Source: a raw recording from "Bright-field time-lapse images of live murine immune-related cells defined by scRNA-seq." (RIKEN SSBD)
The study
The depositors filmed single live mouse cells in bright field, then isolated each with an automated cell picker and profiled it by single-cell RNA sequencing, which gave its type. One set covers three cell lines (T cell, leukemia, hematopoietic progenitor), imaged as a mixture (inferred from the file name); another covers primary blood CD4+ T, CD8+ T and B cells.

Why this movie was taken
It is one of many recordings linking a cell's appearance over time to its sequenced type; it was not chosen for any event. It shows one cell assigned to the leukemia line. No treatment or control is recorded; medium, temperature and substrate are unknown. Nikon Ti2-E inverted microscope, 20x objective, one focal plane, no fluorescent marker: grey levels are optical contrast and depend on focus. 30 frames, 1 min apart, 0 to 29 min. The field is 32 x 32 µm, enlarged 4x from 100 x 100 px (0.08 µm per pixel as shown), with one fixed contrast and no averaging. The crop appears re-centred on the cell in each frame (inferred), so travel across the dish cannot be read.

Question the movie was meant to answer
What do the shape, outline and internal texture of a live cell of this type look like in bright field, and do they change over half an hour?

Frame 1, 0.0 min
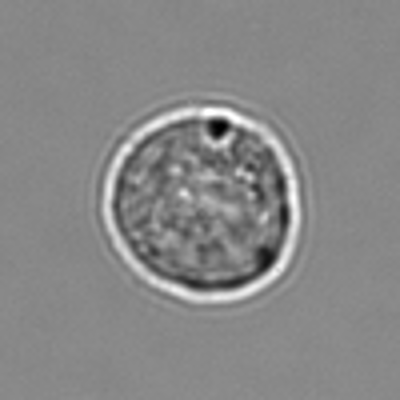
The system is a single mouse leukemia-line cell, assigned to that type by sequencing after filming. Cells of such lines typically grow unattached, with a large nucleus in a thin layer of cytoplasm holding mitochondria, vesicles and lipid droplets. An actomyosin cortex beneath the plasma membrane sets their shape: even tension rounds the cell, while local weakening or actin growth produces blebs or protrusions. Without a label, contrast comes from refractive differences, so the movie probes whether cortex and organelles rearrange over half an hour, not what any molecule does.

At the start the cell is rounded, about 14–15 µm across, with a smooth, continuous margin and no bleb, protrusion or constriction. This fits an evenly tensed cortex and an intact membrane, though one frame cannot establish viability. The interior is densely granular, with small refractile bodies clustered toward one flank, probably vesicles or droplets in the cytoplasm. No nuclear border can be separated from this texture in the single focal plane, so cell-cycle stage is unreadable. A compact, strongly contrasting body about 1.5 µm wide lies just inside the margin, and a weaker patch sits at the periphery well around from it. The first could be a lipid droplet, a vacuole or a small surface bleb seen from above; its later movement may help decide.

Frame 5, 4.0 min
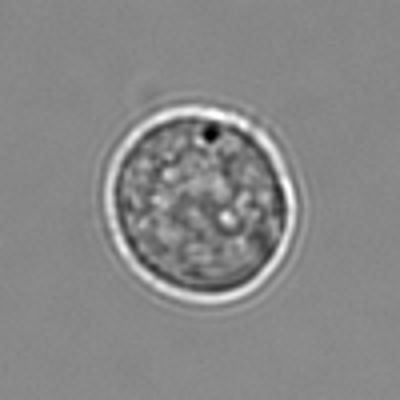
The cell is reshuffling its cytoplasm while its cortex keeps it round. The refractile bodies on one flank draw into a tight group at 1 min, then spread, and by 4 min a single prominent one lies deeper in the cell. Motor transport along microtubules and actomyosin-driven stirring could move vesicles this way, but thermal motion or drift through the focal plane could also contribute, and granules cannot be matched reliably at one-minute sampling.

The margin flattens slightly on one side at 3 min and that stretch is curved again at 4 min, while the two axes of the cell never differ by more than about 7%: a small fluctuation that cortical tension probably evens out. The weaker peripheral patch is gone by 2 min, so it was probably a passing surface contour or an organelle leaving focus.

The compact body keeps its place near the margin, arguing against large rotation of the cell in this plane. Blebs in other cells usually retract within a minute or two (PMC4632591), so its persistence favours a droplet or vacuole; its smaller size at 4 min may only reflect focus.

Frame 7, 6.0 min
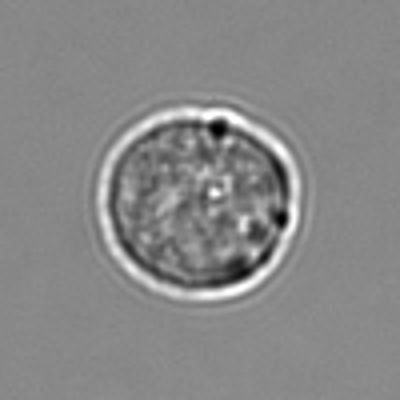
The cell's surface is becoming locally uneven, while its overall round form and size hold. At 5 min the margin bulges shallowly on the side opposite the compact body, and a thin streak runs inward from one flank. By 6 min that bulge has smoothed out, and a second compact, strongly contrasting body sits at the margin near where the streak was, beside a slight dent. Further dense patches lie along the neighbouring periphery. Small actin-driven folds or protrusions, or minor blebs where the cortex is weak, could produce this; organelles coming into focus at the edge are the main alternative.

The first compact body now touches the margin, and the outline bulges over it beside a small notch. This weakens my earlier preference for an internal droplet or vacuole: a surface fold or protrusion is now at least as likely, though a droplet pressed against the cortex remains possible.

A bright refractile body appears near the cell centre at 6 min, but it cannot be matched to the one at 4 min.

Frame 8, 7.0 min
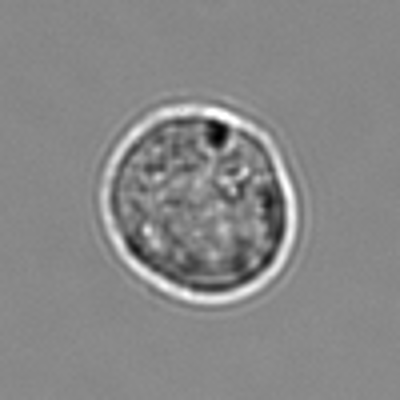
The cell's cortex is now bending the whole outline rather than small spots. Within a minute the round margin flattens along two stretches, one on the flank between the two compact bodies and one roughly opposite, leaving a blunt, slightly skewed shape of about the same size. Uneven actomyosin tension, or a slight roll of a cell that is not a perfect sphere, could each do this.

The second compact body and its dent are gone, with only a diffuse dense patch just inside the margin nearby. Such a short life fits a small fold or bleb being reabsorbed, though an organelle leaving focus would look the same.

The first body persists but looks larger and reaches further inward, and the bulge and notch over it have smoothed out. This again leaves droplet, vacuole and surface fold all open; focus may explain part of the size change.

Several refractile bodies now lie grouped between the centre and the flattened flank, so the cytoplasm is still rearranging.

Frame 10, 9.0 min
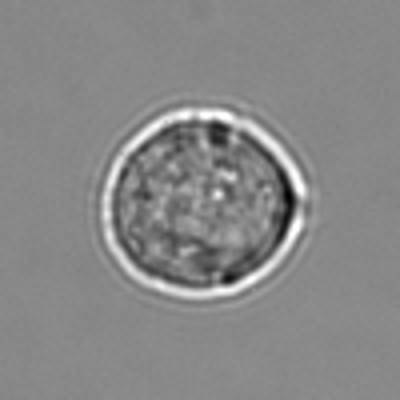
The cell's cortex keeps reshaping the outline, and the deformation seems to be travelling around the periphery. The fullest part of the margin lies opposite the compact body at 7 min and shifts along the neighbouring flank at 8 min, where the side behind it flattens. By 9 min that flank ends in a blunt corner between two straightened stretches. The first compact body keeps its position, so simple in-plane rotation is unlikely; tilting out of the plane remains possible.

A thin line parallel to the margin, already present at 7 min but missed in my last note, shifts the same way. It could be the old cortex beneath a broad, shallow bleb, and in other rounded cells such bulges can circulate around the edge. A membrane fold or an optical fringe would look similar.

At the corner the margin's contrast breaks over a dense band, probably from steep curvature rather than rupture, since the cell keeps its size and granular interior. Another dense body appears at the far margin at 9 min, while the first fades and shrinks, perhaps through focus.

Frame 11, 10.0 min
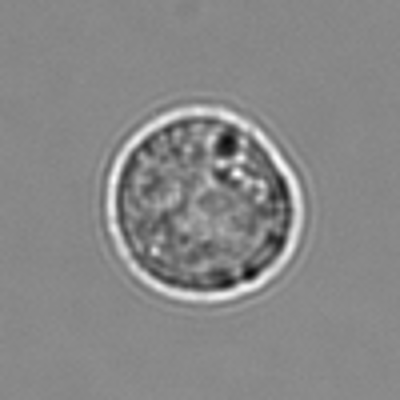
The cell's cortex has pulled the blunt corner back into a round outline within a minute, so the deformation was reversible. The cell is now about equally wide in both directions, with only a shallow flattening between the first compact body and the former corner. The margin is continuous where its contrast had broken, which supports curvature rather than rupture. Cortical tension, or reassembly of actin beneath a bleb, could restore the shape; a tilt of the cell could mimic this.

The first compact body is now sharply defined and lies just inside the margin, swinging the balance back toward a droplet or vacuole. Refractile bodies form an arc beside it, bordering a smoother central region that may be the nucleus, though no envelope is resolved.

The second dense body persists beside a slight dent. Both bodies have shifted toward the former corner, in opposite senses around the cell, which rules against simple in-plane rotation. The line parallel to the margin is clearer near the dent, still fitting a fold or old cortex.

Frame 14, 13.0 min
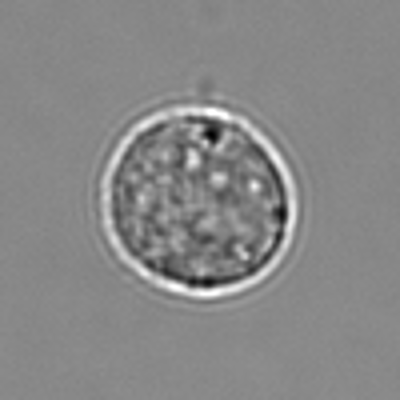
The cell's cortex deforms again and recovers within about two minutes, which suggests repeated local changes in tension. The cell is still nearly round at 11 min. By 12 min the flank beside the first compact body straightens and ends in a blunt corner close to the earlier one, and at 13 min it is mostly rounded again. This return to the same region weakens my suggestion of a bulge travelling around the periphery; a recurrently weak or contractile patch is at least as likely, and rocking of a non-spherical cell remains possible.

The first compact body touches the margin at 12 min, then sits just inside it and looks smaller. It has shifted away from the corner region, as has the second dense body if it is the patch still visible at 13 min, reversing their earlier drift. Cortical flow or tilting could do this.

The arc of refractile bodies has dispersed, consistent with continued cytoplasmic rearrangement, and the smoother possible nuclear region is no longer distinct, perhaps through focus.

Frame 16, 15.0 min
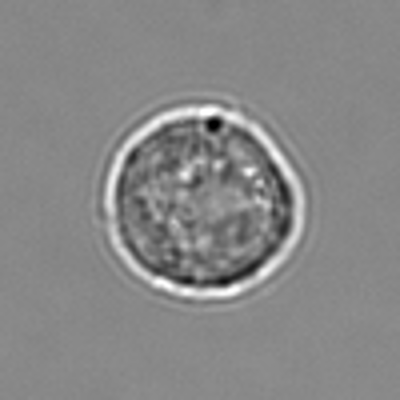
The cell's cortex deforms in the same region for a third time, strengthening the case for a recurrently weak or contractile patch over a bulge circling the whole edge. At 14 min the flank next to the compact body slopes and the cell is fullest beyond it. By 15 min that flank is nearly straight and meets a second flattened stretch at a blunt corner. Stiffer or more contractile cortex along the flats could push cytoplasm toward the corner; rocking of a non-spherical cell remains possible. The margin stays continuous and the cell's size holds.

The compact body touches the margin at 14 min and stays beside it as a sharply bounded, round structure at 15 min. Its persistence while the nearby cortex bends favours a droplet or vacuole, though an attached surface body is not excluded. By contrast, a small dense spot on the neighbouring flank lasts only one frame.

Refractile bodies again form an arc beside a smoother central region at 15 min. Its return modestly supports a nucleus that excludes organelles, but focus could also reveal it.

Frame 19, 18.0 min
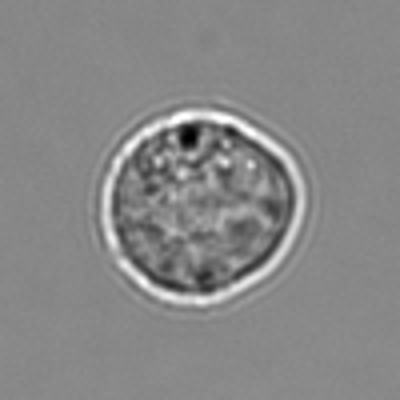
The cell's cortex relaxes and flattens again, but now farther round the periphery. The corner softens into a rounder outline by 16 min; at 17 min a flank beside the compact body straightens, and at 18 min two flattened stretches border a broad bulge. The first of them lies roughly 25° beyond the place that had straightened at 15 min, so the deformation is no longer fixed to one patch. The thin line parallel to the margin is back inside the bulge, possibly the old cortex beneath a shallow bleb, though a fold or optical fringe remains possible.

The compact body moves nearly 2 µm around the periphery, mostly after 16 min, and lies slightly deeper by 18 min, which favours a droplet or vacuole. The flattened flank and the bulge shift in the same sense by a similar angle, so a small in-plane turn of the whole cell probably contributes here, unlike earlier.

Most bright refractile bodies now cluster near the compact body, leaving the rest of the interior less sharply granular. Organelles may be gathering on one side of a nucleus, but tilt or focus could also reveal this asymmetry, since fine texture in the middle of the cell weakens at 17 min and stays weak at 18 min.

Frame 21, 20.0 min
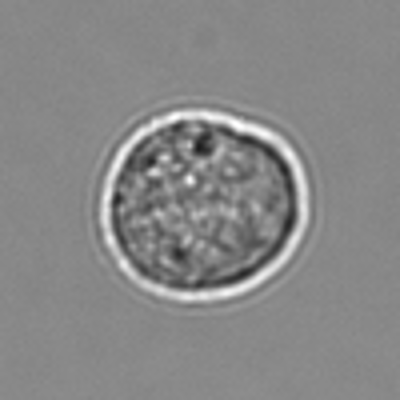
The cell's flattened stretch keeps travelling around the periphery, and the bulge follows it. The flank that was flat at 18 min is rounded by 19 min and part of the bulge by 20 min, while the flattening has moved on toward the compact body, where it now ends in a small notch. A single fixed patch that is too contractile would not explain this. Tension that moves along the cortex would, and in mouse embryo cells contraction waves do travel around the surface, though with periods of only 80 to 150 seconds (PMC8982894). Slow rolling of an uneven cell remains possible.

The compact body slides about 1 µm the opposite way, back toward the notch, and touches the margin at 19 min, then lies about 1 µm deeper and fainter at 20 min. Moving against the outline, it argues against a rigid in-plane turn over these two minutes. A clear gap from the margin favours a droplet or vacuole, though a surface body on the cell's upper or lower face would look the same.

The refractile bodies move around the cell in the same sense as the bulge, staying on the side away from it and leaving it smoother. Cytosol flowing in ahead of organelles, or a nucleus there, could do this. The line parallel to the margin appears along different stretches at 19 and 20 min, which weakens its reading as old cortex and favours an optical fringe.

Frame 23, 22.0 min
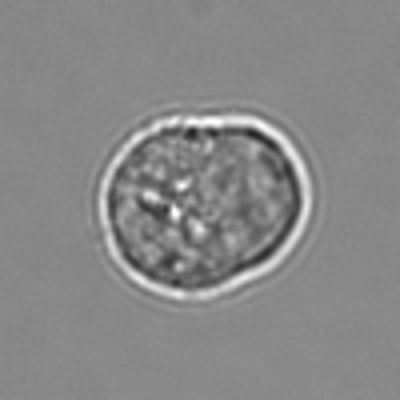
The cell lengthens and sorts into a granular part and a smoother, broad bulge. At 21 min the stretch between the compact body and the bulge flattens, and the opposite flank does the same. By 22 min both are almost straight, with dips no deeper than about 0.1 µm, and the cell measures about 16.5 by 14 µm, its most elongated so far. Contractile cortex along both flanks could squeeze cytoplasm toward the bulge, or a weakened cortex there could let it expand; rolling of an uneven cell remains possible. Two straightened flanks without a real waist are no evidence of division.

The organelle-rich side continues around the cell and well past the compact body, so that by 22 min the refractile bodies, now fewer and brighter, lie in an oblique band on the far side from the bulge. Since the compact body turns much less, the organelles are moving relative to it, by cytoplasmic flow or because bodies at different depths shift unequally as the cell tilts. Organelles gathering beside a nucleus could give the same sorting, although one focal plane shows only part of them.

The compact body returns to the margin at 21 min, then looks smaller and flattened beside a beaded edge. That weakens the case for a free internal droplet and reopens a surface fold or attached body.

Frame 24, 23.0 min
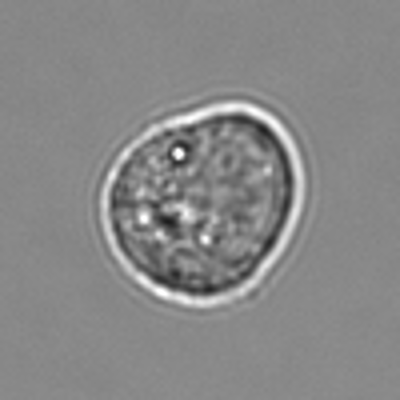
The cell appears to turn within the plane while keeping its elongated, two-part organisation. Both straightened flanks, the long axis and the organelle-rich side all shift the same way around the periphery, by roughly 10–30° in one minute. That makes rotation of a partly rigid, uneven cell more likely here than a new contraction at each place. The cortex probably still adjusts locally, because the flanks shift less than the long axis; both remain nearly straight.

A sharp, highly refractile sphere now lies about 2.5 µm inside the margin, farther around by about 17° than the compact body was at 22 min. That fits the compact body carried along by the turn, moved deeper and reversed in contrast by its new depth. The whole interior gains contrast in the same minute, so a tilt or a change of focal level probably contributes. A lipid droplet or dense vesicle is favoured, although a body on the cell's upper or lower face would look the same. Small dense spots remain along the nearby margin, so the flattened structure at 22 min may instead have been a separate fold or organelle.

The bulge remains smoother than the granular side, supporting exclusion of organelles, possibly by a nucleus.

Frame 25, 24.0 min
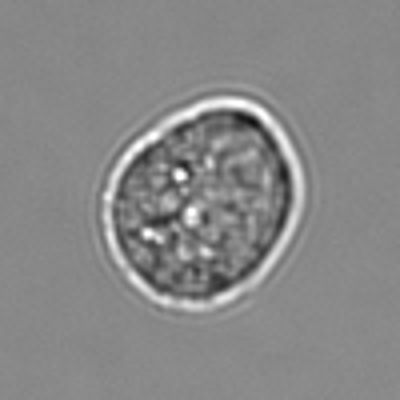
The cell stays elongated and keeps turning, rather than rounding up. At about 17 by 14 µm it is as long as at any earlier time, and its long axis and the straight flank near the sphere have moved on in the same sense, by about 10° and 25°. The bulge has narrowed into a blunter-pointed end, and the slight dip on the opposite flank nearly disappears. Further roll of an uneven cell could do this, as could cortical tension shifting along with the flanks.

The refractile sphere, if matched correctly, moves from roughly 2 to 3.5 µm inside the nearest margin. The other bright bodies appear to shift about 1 µm the same way, away from that flank, while the flank itself moves slightly outward. This shared displacement suggests bulk cytoplasmic flow or a tilt of the whole cell more than separate motor-driven runs, though the sphere's larger shift may include its own movement. The depth favours a lipid droplet or dense vesicle, but a body on the upper or lower face could look similar.

The former bulge still lacks large refractile bodies, yet now shows more fine texture while the interior as a whole gains contrast, so its smoothness was partly a matter of focus and a nucleus there stays unproven.

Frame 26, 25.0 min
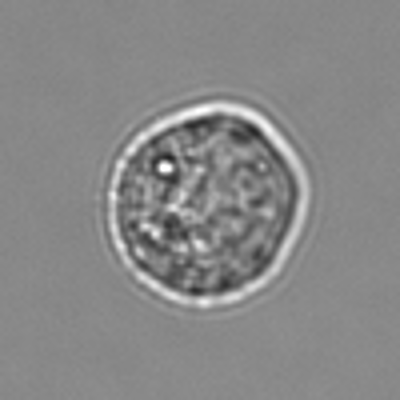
The cell's cortex turns the blunt-pointed end seen at 24 min into a nearly straight stretch between two soft corners, while the rest of the outline becomes rounder and its overall size holds. Flattening at a place that had just been the fullest again points to tension that shifts around the cortex, although continued rolling of an uneven cell could produce the same silhouette.

The refractile sphere, if matched correctly, moves just over 1 µm, roughly back toward the flank it had left. The paired bodies nearby shift much less, so bulk flow or whole-cell drift explains this step less well than the shared movement at 24 min. Motor transport or local stirring is plausible, while tilt could still move bodies at different depths unequally.

The bright central body fades into smaller spots, probably through defocus. Fine texture and a small refractile spot now appear in the former smooth bulge, so organelles are not wholly excluded from it, but the coarser bodies stay concentrated on the same opposite side of the cell.

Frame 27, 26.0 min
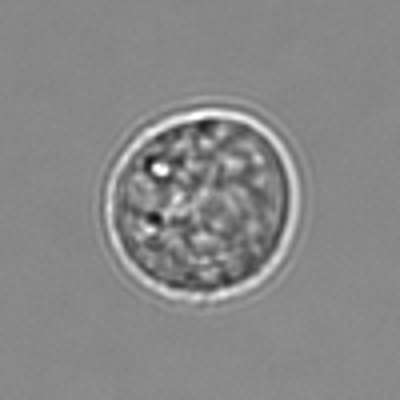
The cell's cortex evens out within a minute: the straight stretch and both soft corners seen at 25 min give way to an almost circular outline. The projected width falls slightly, from about 15.5 to just under 15 µm, and the silhouette loses about 6% of its area. Rounding while the silhouette shrinks fits cortical tension drawing a slightly spread or lopsided cell toward a sphere, making it taller. A roll showing a rounder face, or a focus shift, could look the same, so this does not show volume loss.

The refractile sphere holds its place relative to the cell centre, so the outline changed without carrying it along, which argues against a large whole-cell roll. It now looks slightly elongated, perhaps from a neighbouring vesicle or from focus. The paired bodies merge into one bright spot beside a new dense one, probably a change in depth.

Coarse granules now extend through the former smooth bulge, but the strongest ones remain on the side they held at 25 min. The organelle asymmetry therefore outlasts the change in outline, though in milder form, which leaves a nucleus on the smoother side possible.

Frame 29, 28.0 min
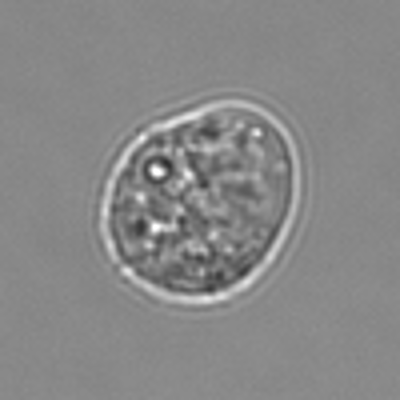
The cell's cortex loses its brief roundness and rebuilds the lopsided shape. At 27 min the flank near the refractile sphere and the roughly opposite flank both flatten. By 28 min the first is slightly concave beside a broad bulge, and the cell is longer obliquely, about 17 by 14 µm. Paired contraction pushing cytoplasm into the bulge, or cortical weakening there, could do this.

The margin loses contrast at 27 min, most strongly around the bulge, where it falls by about 40–50%. A change of focal level explains the overall fading; the stronger loss at the bulge could mean that this part lies at a different height or has a thinner edge.

The sphere barely moves while the nearby margin bends, which argues against a large whole-cell roll and favours local cortical change. Its steady depth, nearly 3 µm inside the margin, fits a lipid droplet or dense vesicle.

The larger refractile bodies still concentrate away from the bulge, as they have since 22 min. Its persistence as the outline rounds and lengthens again supports a real internal asymmetry, possibly with a nucleus on the bulge side, though no envelope is resolved. Tiny bright spots at the margin may be membrane folds or organelles against the edge.

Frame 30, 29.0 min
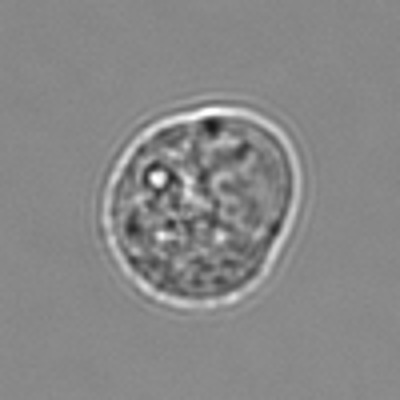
The cell's cortex swaps its bends between flanks again. The concave flank near the refractile sphere fills out, leaving only a slight kink, while the flank beyond the broad bulge flattens and dips. Dense patches now mark the margin at both ends of the bulge, probably where folded or sharply curved cortex borders it, though organelles against the edge could look similar. Local tension shifting around the cortex fits best. The sphere and the paired bodies move together by under 1 µm, much of it shared with the outline, so a large roll is unlikely and the sphere still fits a lipid droplet or dense vesicle.

The bulge stays poor in large refractile bodies but contains curved, mottled texture, compatible with a nucleus or mitochondria; no envelope is resolved.

Over half an hour, the cell keeps roughly its size and a continuous margin while reversibly reshaping within minutes. This suggests an active cortex and intact membrane, with no sign of division or breakdown, but without a label or perturbation, actomyosin's role remains inferred.

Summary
A rounded, suspended cell is held in shape by a tensed actomyosin cortex; in suspended fibroblasts, myosin II in that cortex also drives shape fluctuations (PMC4275901). This leukemia-line cell, about 15 µm across, began round (0 min). From 7 min its margin repeatedly flattened and recovered, with one flank flat on and off between 9 and 15 min beside a blunt corner. From about 15 to 24 min the flattened stretch, the bulge beside it and the organelle-rich side of the cytoplasm all moved around the cell in the same sense, by roughly 100°. Meanwhile the cell lengthened to about 17 by 14 µm (22–24 min). It was almost circular at 26 min and long and lopsided again at 28–29 min. Shifting cortical tension and slow rolling of an uneven cell both remain possible; rolling or turning is most likely at 22–24 min.

A compact dark body near the margin dominated until about 21 min, and a bright refractile sphere lay deeper from 23 min. Larger refractile bodies stayed on the side away from the bulge from 22 min to the end. The cell kept its approximate size (silhouette 165–187 µm²) and a continuous margin, without visible division or breakdown.

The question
The movie answers the question clearly for this cell, but not for its type. The cell is round to slightly lopsided, with a mostly smooth outline, no long protrusion, and a granular interior holding a few strongly refractile bodies. Shape and texture both change over half an hour, often within a minute, while approximate size does not. The frames at 0, 9, 18, 24 and 29 min show the range. Three other cells of this line, filmed the same way, look quite different: they elongate, extend and withdraw protrusions, and two keep a persistent stalk-like process. One progenitor-line cell and one T-line cell, by contrast, are rounded like this one, the first smaller and the second with a more knobbly margin. Round shape therefore does not mark the leukemia line, and this cell may be in a resting or rounded state of it. Variation of this kind is known elsewhere: only 10–38% of cultured human chronic lymphocytic leukemia cells polarise spontaneously (PMC7010256). Focus and tilt confound the texture more than the outline, especially from 27 min, and no nucleus is resolved.

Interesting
1. The cell's flattened stretch travelled around the margin at roughly 10° per minute from 15 to 24 min, and the organelle-rich side went with it, while the compact body turned only about 20° up to 22 min. A rigid in-plane turn alone does not fit; a travelling band of cortical tension or an out-of-plane roll could. Contraction waves circling mouse embryo cells repeat every 80–150 seconds (PMC8982894), much faster than this. The repeated flattenings between 6 and 18 min showed no three-minute rhythm, but one-minute sampling would blur fast waves. Focal stacks with labelled myosin and a bead on the surface would separate the two.

2. The cell's dark peripheral body and later bright sphere may be one lipid droplet or vesicle seen at different depths. The jump in position (about 17°) matches the turn of the cell at that minute, and in another leukemia-line cell a similar compact body looks dark in some frames and bright in others. Confidence is moderate, because two separate objects remain possible and another dark body sits at the margin at 29 min. Focal stacks with a neutral-lipid dye would decide.

3. The cell may have been starting to polarise: it lengthened from 22 min, its large refractile bodies stayed opposite the bulge, and the bulge's edge grew faint at 27–28 min. Migrating T cells gather endo-lysosomes at the rear (PMC13503823), and the other cells of this line are elongated. Confidence is low, because the cell rounded again at 26 min and focus shifted at 27 min. A longer movie with DNA, lysosome and actin labels would test this.

